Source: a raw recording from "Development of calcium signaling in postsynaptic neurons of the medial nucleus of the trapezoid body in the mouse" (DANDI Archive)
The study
MNTB neurons are glycinergic auditory brainstem relay cells, each driven by a giant glutamatergic synapse, the calyx of Held. Calcium was imaged in slices from mice aged one day to three weeks, spanning hearing onset (about day 12), during receptor agonists or electrical stimulus trains, to ask how calcium signalling changes with age.

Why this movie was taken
It is one of many such recordings, not chosen for what it shows. Male mouse, labelled postnatal day 7 (its dates give day 5). The agonist is labelled AMPA, but the file was named NMDA when acquired, so its identity is uncertain. Application times and doses are not stored. Widefield GCaMP fluorescence brightens as calcium rises. Left: fluorescence at fixed contrast, uncorrected for bleaching. Right: dF/F against each pixel's first 40 s, roughly bleaching-corrected using the last 40 s; dark grey is no change, black -5.2%, white +15.7%. Paired light and dark edges suggest movement; slowly darkening cells may be bleaching; horizontal bands or uniform shifts may be optical. Motion is uncorrected. 100 frames, every second raw frame, about 6 s apart, 0 to 594.9 s; pixels binned 4x4. Scale not recorded; orientation may be rotated or mirrored.

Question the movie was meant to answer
Does calcium in MNTB cells change during the recording with agonist application and, if so, when, in which cells and for how long?

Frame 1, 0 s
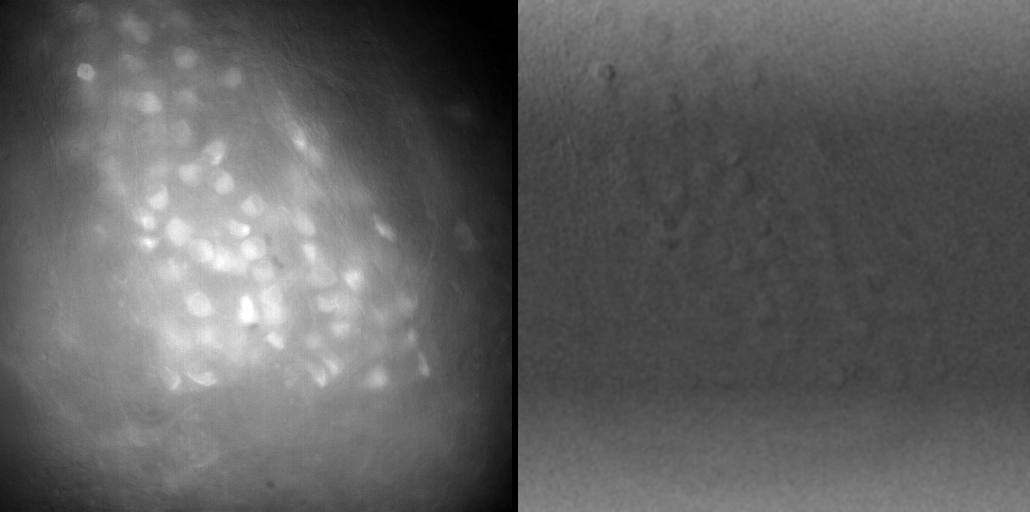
The MNTB's principal neurons sit at rest in this slice from a mouse pup about a week short of hearing onset. Dozens of rounded, GCaMP-expressing somata form a tilted cluster, with fibre-like streaks along one flank that are probably axons or processes. The diffuse glow between cells probably combines neuropil and out-of-focus somata. Because expression and depth also set brightness, a brighter soma need not hold more calcium.

In the intact brainstem, each neuron is normally driven by one calyx of Held, whose glutamate opens AMPA and NMDA receptors, and the neuron relays the signal as glycinergic inhibition. At this age the calyx is still maturing, and activity in vivo comes from spontaneous cochlear bursts, a drive the slice has lost.

Bath agonist bypasses the calyx. AMPA would depolarise the cells and admit calcium mainly through voltage-gated channels, plus any GluA2-lacking receptors; NMDA receptors pass calcium directly once depolarisation relieves magnesium block. Pumps, exchangers and stores then clear it.

Relative to their own first 40 s, the somata show no clear calcium rise: most barely stand out from the surrounding tissue, and the faint paired edges suggest slight movement. The paler bands cross cells and background alike, so they are probably optical.

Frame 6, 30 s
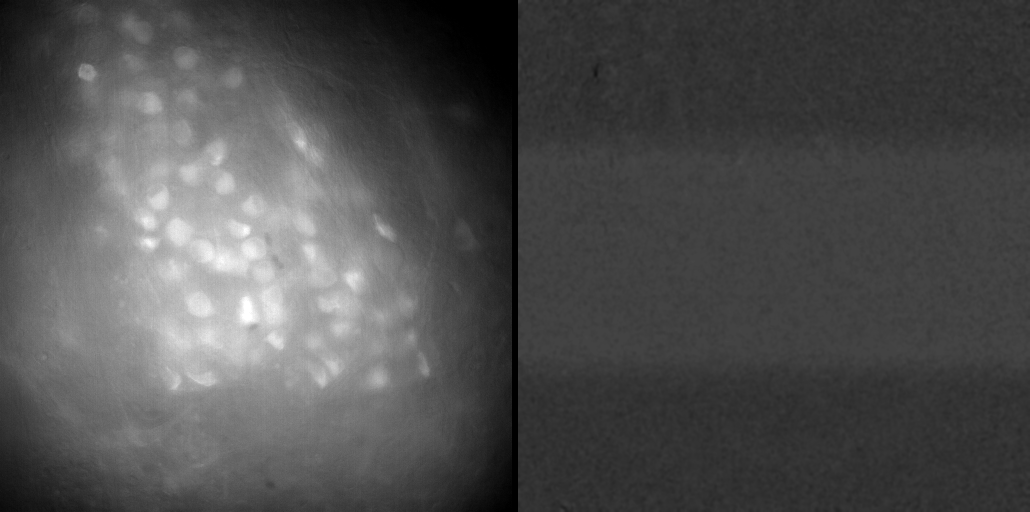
The MNTB neurons stay at rest through these 30 s, with no soma or fibre-like streak showing a calcium rise that stands apart from its surroundings. The paired edges around the somata have nearly gone, leaving one dark fleck beside the bright, isolated cell at the cluster's sparse end. That does not mean the slice has settled: the tissue creeps steadily toward the streaked flank throughout, and the edges fade because cells now lie close to their average position during the baseline. The bands flip between pale and dark within one sampling step across cells and empty tissue alike, which strengthens the optical reading.

This quiet suggests that either no agonist has reached the cells yet or it is still too weak to drive detectable calcium entry. It fits neurons cut off from cochlear bursts, with resting influx and clearance in balance. Two limits apply: these frames help define the baseline, so a steady elevation would be hidden, and isolated spikes could produce transients too brief or small to catch at 6 s intervals.

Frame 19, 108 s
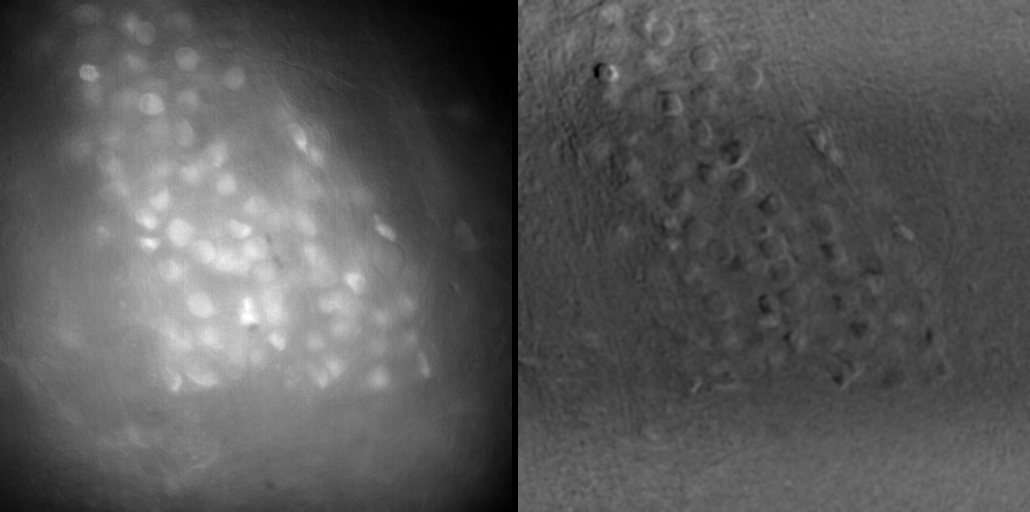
The MNTB neurons still show no clear agonist-driven calcium rise; what builds from about 42 s to 108 s is most likely slow movement of the slice. Somata acquire paired dark and pale edges that deepen steadily, and the bright isolated cell at the sparse end shifts slightly toward the fibre-streak flank. Other somata show dark centres with pale rims, which suggests some focus change too. Calcium filling a cell should instead brighten the whole soma. A few somata and one elongated profile in the streaked flank do turn faintly paler, but so gradually and weakly that focus could explain it.

The drift is a smooth continuation of the creep during the baseline and amounts to less than a tenth of a soma's width over this stretch. It could be relaxation, a perfusion change or tissue swelling. Agonist-driven ion and water entry can swell neurons, but nothing here singles that out. The net darkening of some somata may reflect defocus or bleaching rather than falling calcium.

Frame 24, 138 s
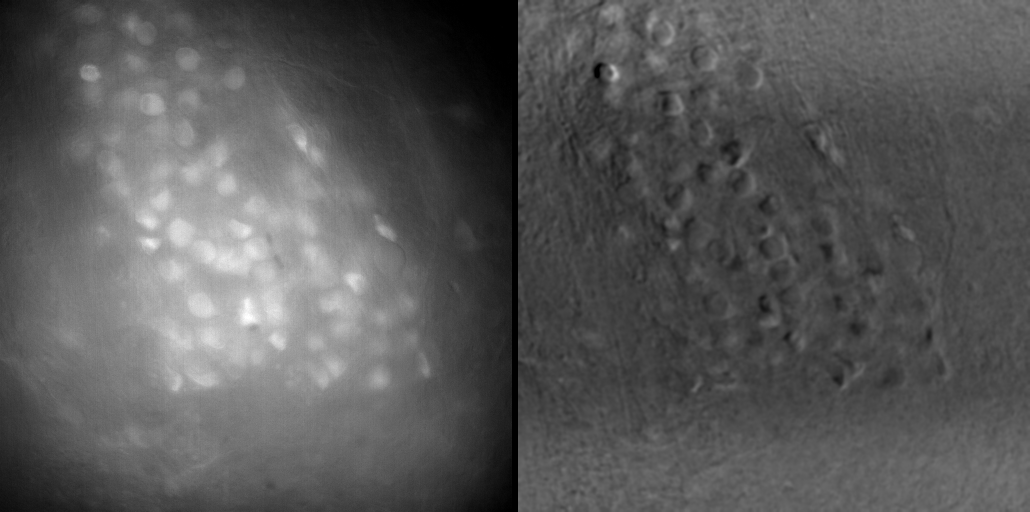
The MNTB neurons still show no detectable agonist response between 108 and 138 s: no soma brightens as a whole, and no group of cells rises together as expected if drug reached the nucleus and opened their receptors. The tissue instead keeps creeping. The paired edges around somata persist and sharpen slightly, and thin fibre-like lines along the streaked flank and in the cell-poor tissue beyond it gain similar edges. Because these structures shift along with the somata, movement of the whole slice explains the pattern better than swelling of the neurons alone, though general tissue swelling remains possible.

The two elongated profiles in the flank stay mildly pale, with darker borders and no clear onset, so displacement or focus probably accounts for them too. Either agonist has not yet arrived, or any calcium entry is too small to show through the out-of-focus glow, which dilutes each cell's fractional change.

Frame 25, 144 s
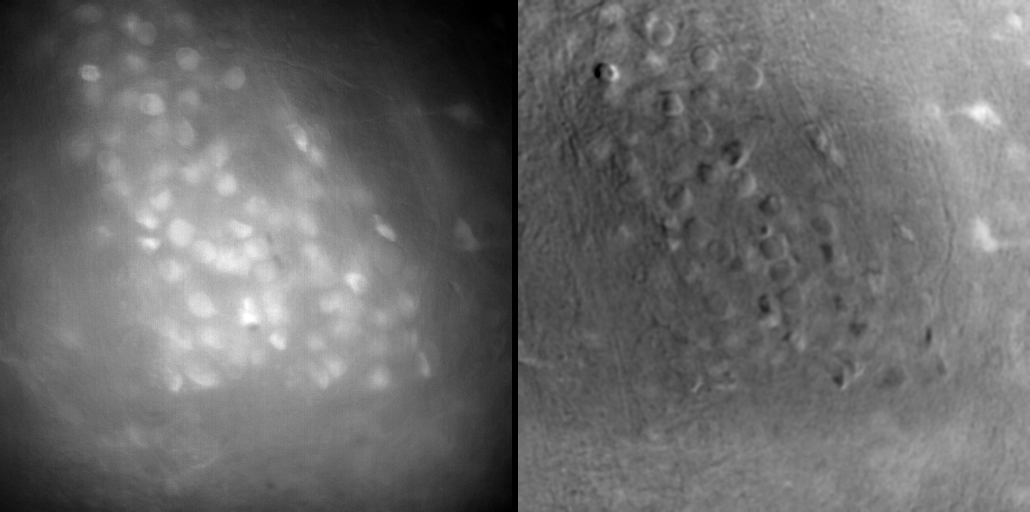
Calcium has now risen sharply, most strongly in cells outside the main MNTB cluster, the first convincing response of the recording. Within one 6 s step, at least two angular somata beyond the streaked flank brighten as whole cells, also in the raw fluorescence, and their processes light up. One process runs back toward the cluster and another runs away from it. A third bright soma appears with them at the edge of the field. Slice drift would leave paired edges, and the slice barely moves in this step.

These are probably neurons of a neighbouring group, with calcium entering dendrites as well as soma. The sudden, near-simultaneous onset fits agonist reaching this side and depolarising them until voltage-gated channels or NMDA receptors open. Synaptically driven or spontaneous firing remains possible. The paler haze around them may be active neuropil and out-of-focus cells, although part of the wider lightening looks optical.

A few MNTB principal somata join in the same step. At least four, in the middle of the cluster, toward the flank and toward the far end, lighten across the whole cell by roughly 1% more than the tissue around them. The rise is easy to miss because these cells were already dark-centred and sit in bright out-of-focus light. Most principal somata keep only their movement edges; they may receive drug later, be less sensitive, or be masked.

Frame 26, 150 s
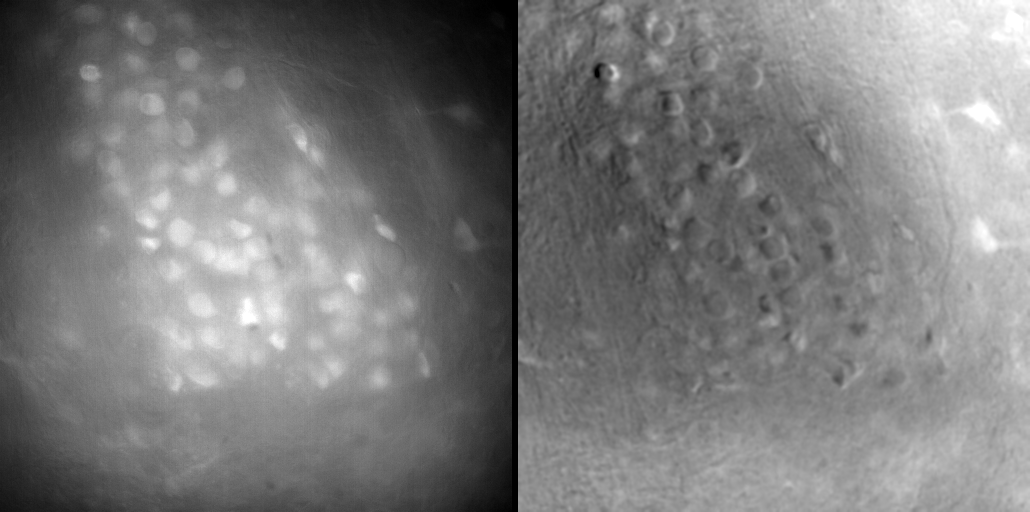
The calcium response now includes a scattered minority of MNTB principal neurons as well as the cells outside. Several more somata brighten as whole cells at 150 s, mainly on the side of the cluster away from the flank and at its far end, while two of those that began at 144 s, one mid-cluster and one toward the flank, rise further. With the slice almost still and their neighbours unchanged, calcium entry explains this better than movement. The step-by-step recruitment fits drug spreading inward from the flank, or cells reaching the threshold of voltage-gated or NMDA-receptor entry at different moments. Most principal somata show no rise of their own.

Beyond the flank, both angular neurons and the soma at the edge of the field stay bright, so theirs is a sustained rise rather than a single brief transient. The tissue around them brightens in a gradient that fades across the streaked flank, and cell-poor tissue past the cluster's far end and a process on its opposite side lighten too. The likeliest source is calcium in dendrites, axons and out-of-focus cells, perhaps amplified by glutamate released from excited neurons. Part may be optical. Because the nucleus is already bright, the same added light looks smaller there as a fraction, so the gradient exaggerates the difference between nucleus and surroundings.

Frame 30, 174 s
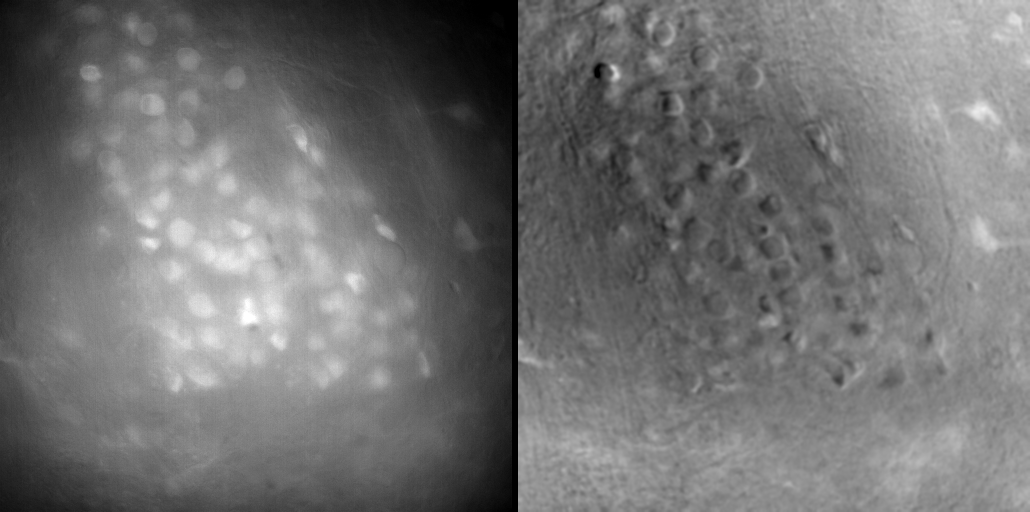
Calcium peaks around 150 to 156 s in both groups and then falls, so clearance now outpaces entry. In the MNTB the responding somata recover quickly: the brightest, in the middle of the cluster and near the flank, are back to their earlier contrast by about 168 to 174 s, and one beside them that peaked at 156 s also fades. Their elevation lasted roughly 20 to 30 s, which suggests brief entry, perhaps a short barrage of spikes, followed by effective extrusion by pumps and exchangers.

The neurons outside decline more slowly. Both angular cells dim as whole cells from about 162 s but remain well above their surroundings at 174 s, with a process still visible on each. That decay is slower than GCaMP's own unbinding, so some entry probably continues. Agonist washing past, receptor desensitisation or inactivation of calcium channels could each reduce entry; these frames cannot separate them. The surrounding glow also peaks at about 156 s and recedes with the cells, which supports a neuropil contribution.

At 168 s one soma at the cluster's far end, near the flank, brightens in a single frame and is normal again at 174 s. A burst of its own spikes could do this, since no neighbour follows.

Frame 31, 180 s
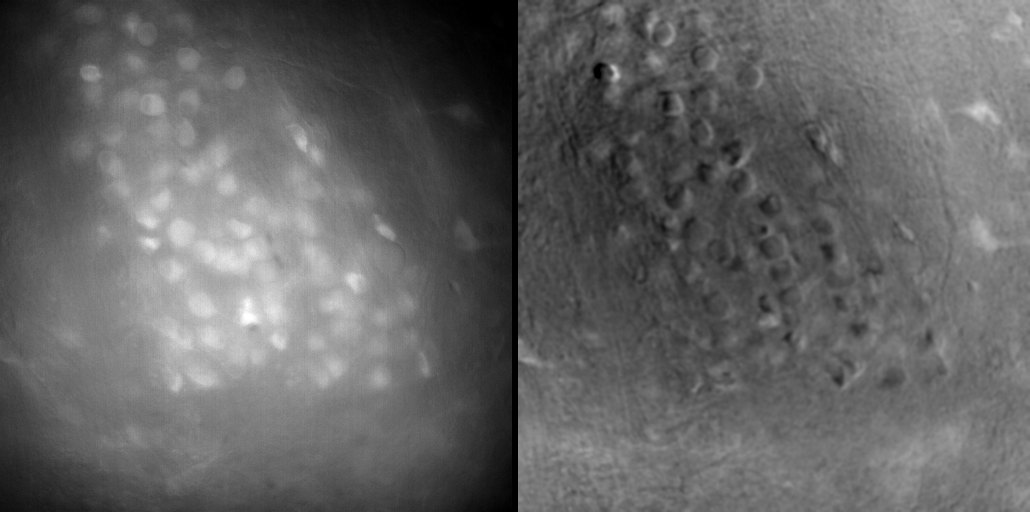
Calcium in the two neurons outside the MNTB keeps falling slowly, with no second rise. Both dim a little more by 180 s, yet their somata and the processes still visible on them remain paler than the surrounding tissue. The lower cell now stands out less than the upper one. That may reflect faster clearance or weaker continuing entry, but a deeper, blurrier cell would also show a smaller fractional change.

The haze around them recedes in the same step, as expected if dendrites, axons and out-of-focus cells are recovering together. The whole field also darkens slightly, including cell-poor tissue, so part of this fall is probably optical and the true calcium decline is slower than it looks.

The MNTB principal neurons that brightened at 144 to 156 s have lost most or all of that contrast, and no further principal cell joins them. Their dark centres and paired edges are nearly as before the response. The contrast in duration suggests that these cells clear calcium faster than the neurons outside, or that their entry stopped sooner.

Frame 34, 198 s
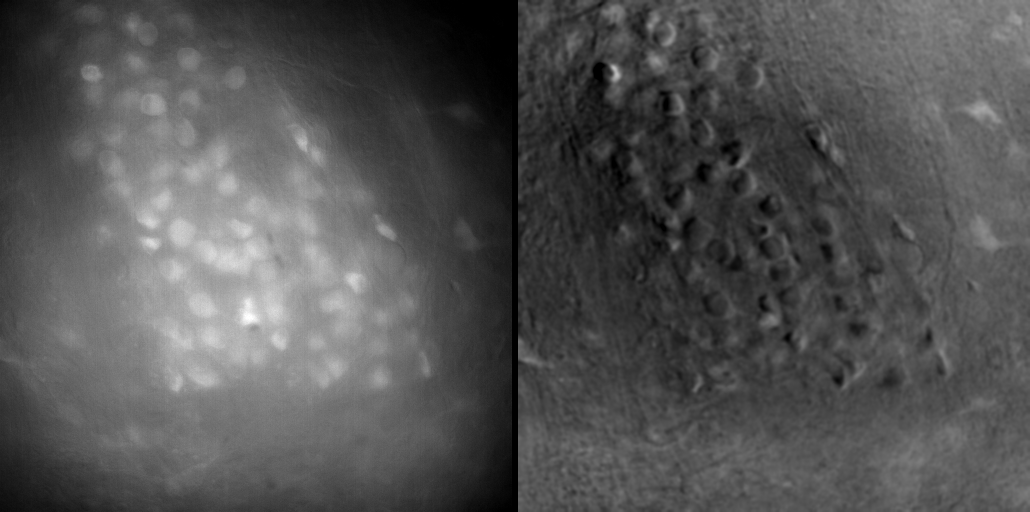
The two neurons outside the MNTB are still slowly recovering. Both dim further between 180 and 198 s, yet their somata and visible processes remain paler than the tissue beside them, about 54 s after onset. The soma at the edge of the field has almost recovered, so clearance differs from cell to cell. The slow tail suggests that residual entry, perhaps through lingering agonist, still partly offsets calcium clearance, and no further cell joins in.

The haze around them recedes too, but the whole field darkens, including cell-poor tissue, so the absolute fall overstates calcium recovery. A shared optical or bleaching-related change probably contributes. Tissue swelling or mild acidification, which dims many GCaMPs, is possible but untested here.

In the MNTB the slice, nearly still during the response, begins to move again toward the flank, and the dark centres and paired edges of the principal somata deepen. This is not good evidence that their calcium fell below rest. No second whole-cell rise is visible, though a small one could be hidden by the movement and general dimming.

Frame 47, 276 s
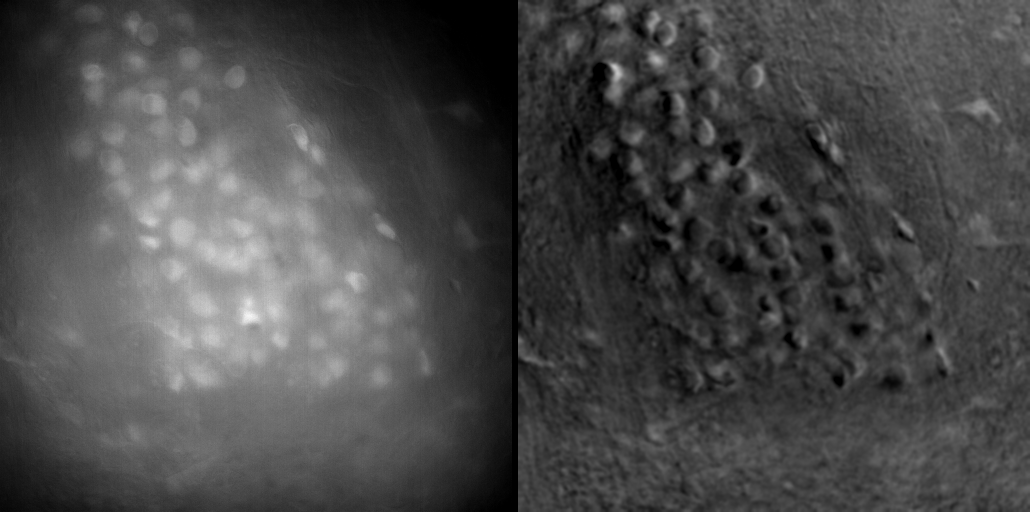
The two neurons outside the MNTB continue a slow recovery, now about 130 s after onset. The lower soma fades almost into its surroundings, though its process remains visible, while the upper one stays clearly paler as a whole cell. The haze around them flattens too, consistent with neuropil recovering alongside them. So long a tail suggests lingering agonist or slow calcium clearance, although tissue displacement could now account for part of the remaining contrast.

In the MNTB, the far-end soma near the flank that flashed at 168 s brightens again at 246 to 252 s and recovers by 258 s. A second brief rise in the same cell, with its neighbours steady, suggests bursts of its own activity.

Several somata at the cluster's sparse end and in its middle grow paler from about 204 to 252 s, and one central cell peaks near 252 s and then fades. A weak calcium rise is possible, but this is also when the slice moves most: many cells gain crescent-shaped edges while somata deeper in the cluster darken. Such opposite, gradual changes fit tilting or a shift through focus at least as well as agonist opening receptors. No abrupt, shared rise like that at 144 s recurs.

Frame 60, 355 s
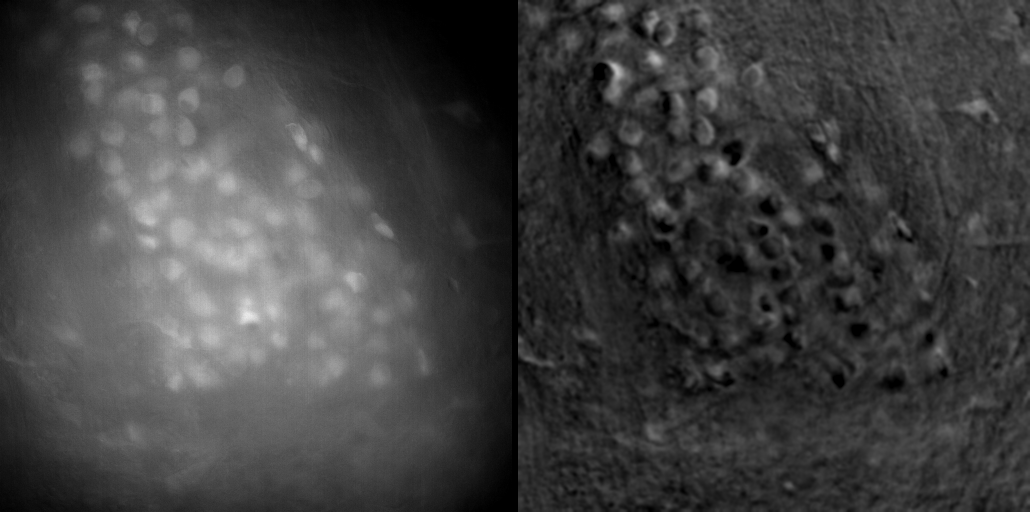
Individual MNTB principal neurons begin to raise their calcium one after another from about 325 s, almost three minutes after the first response. A soma toward the sparse end brightens as a whole cell from about 330 s and peaks near 349 s. One on the side away from the flank, one in the middle of the cluster and one near the streaked flank follow, each climbing over about 20 to 40 s, and another at the sparse end is just starting at 355 s. Each gains several per cent of its local light, also in raw fluorescence, without a matching dark edge and with little change of outline. Refocusing should disturb neighbours in both directions, so calcium entry is more likely, although the flank profiles show that some movement continues. Many other somata stay dark.

Staggered recruitment could reflect drug penetrating to different depths, cells crossing the threshold for voltage-gated or NMDA-receptor entry at different times, or stores and clearance failing in stressed cells. These frames cannot choose.

The far-end soma that flashed at 168 and near 250 s does so again at 318 to 325 s, fully recovering by 331 s.

Outside the nucleus, the upper neuron remains pale some 210 s after onset. A contrast this persistent is increasingly likely to include displacement.

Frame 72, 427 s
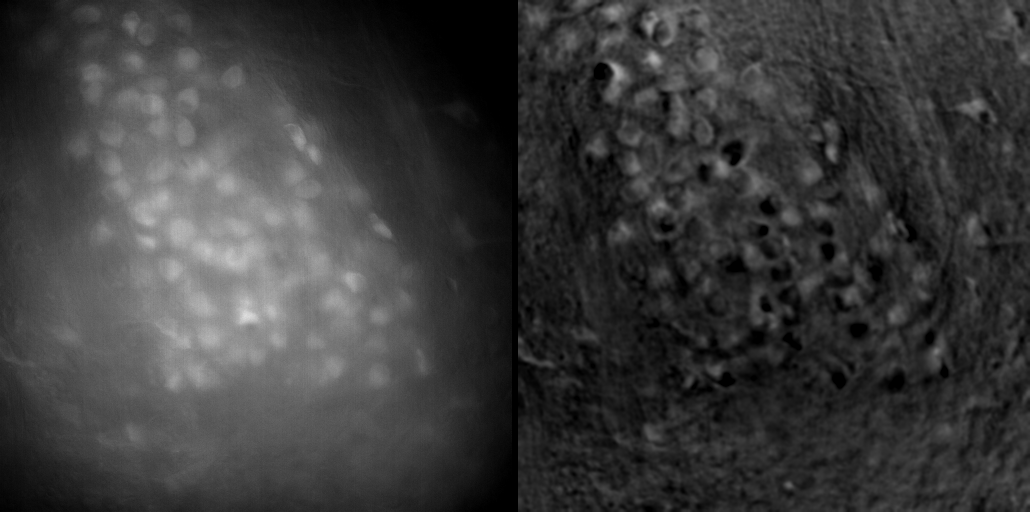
MNTB principal neurons continue to raise their calcium singly, while the first of them recover. A soma at the sparse end brightens steeply between 355 and 367 s and then fades to about half by 415 s. A mid-cluster soma also peaks near 367 s and falls, and the sparse-end soma that peaked near 349 s loses half its rise over the next minute. Other cells then start: one in the middle of the cluster brightens from about 403 to 415 s, and others toward the far end and the flank side from about 410 s. The cells on the side away from the flank and near the flank stay pale.

A climb over tens of seconds followed by a slower fall, at a different time in each cell and with neighbours little changed, fits calcium entry followed by clearance better than movement of the whole slice. It strengthens the reading at 355 s. Focus may still contribute to the slower, plateau-like rises, because the streaked flank sharpens and shifts. Late drug penetration, recurrent firing or slow failure of calcium control could each recruit cells like this, and many deeper somata never join.

Outside the nucleus, the upper neuron stays pale but now has a distinct dark edge, which strengthens displacement as part of its long apparent tail.

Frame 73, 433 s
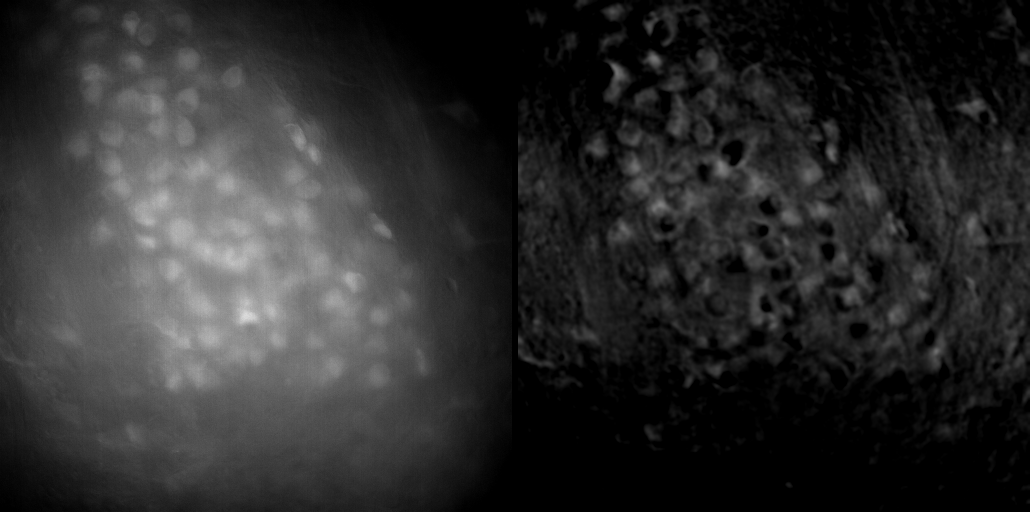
The sudden dimming between 427 and 433 s is not a calcium change in the MNTB. It is strongest in broad bands across the two ends of the field, where it darkens somata, fibre tissue and cell-poor tissue alike, while the middle barely dims, so it is almost certainly optical. Calcium clearance would follow cell outlines rather than straight bands, and neurons at one level of the slice would not all lose calcium together with the empty tissue beside them.

Against this dimmer background, most cells keep their relative contrast: the paler somata near the sparse end and along the streaked flank still stand out, and the dark-centred ones deeper in the cluster keep their shapes and edges. A soma in the sparse half of the cluster and one on the flank side keep gaining contrast, so the one-by-one calcium rises of the past minutes probably continue beneath the flicker. Outside the nucleus, the upper neuron also stays paler than its surroundings with the same dark edge, so its ambiguous mix of residual calcium and displacement is unresolved.

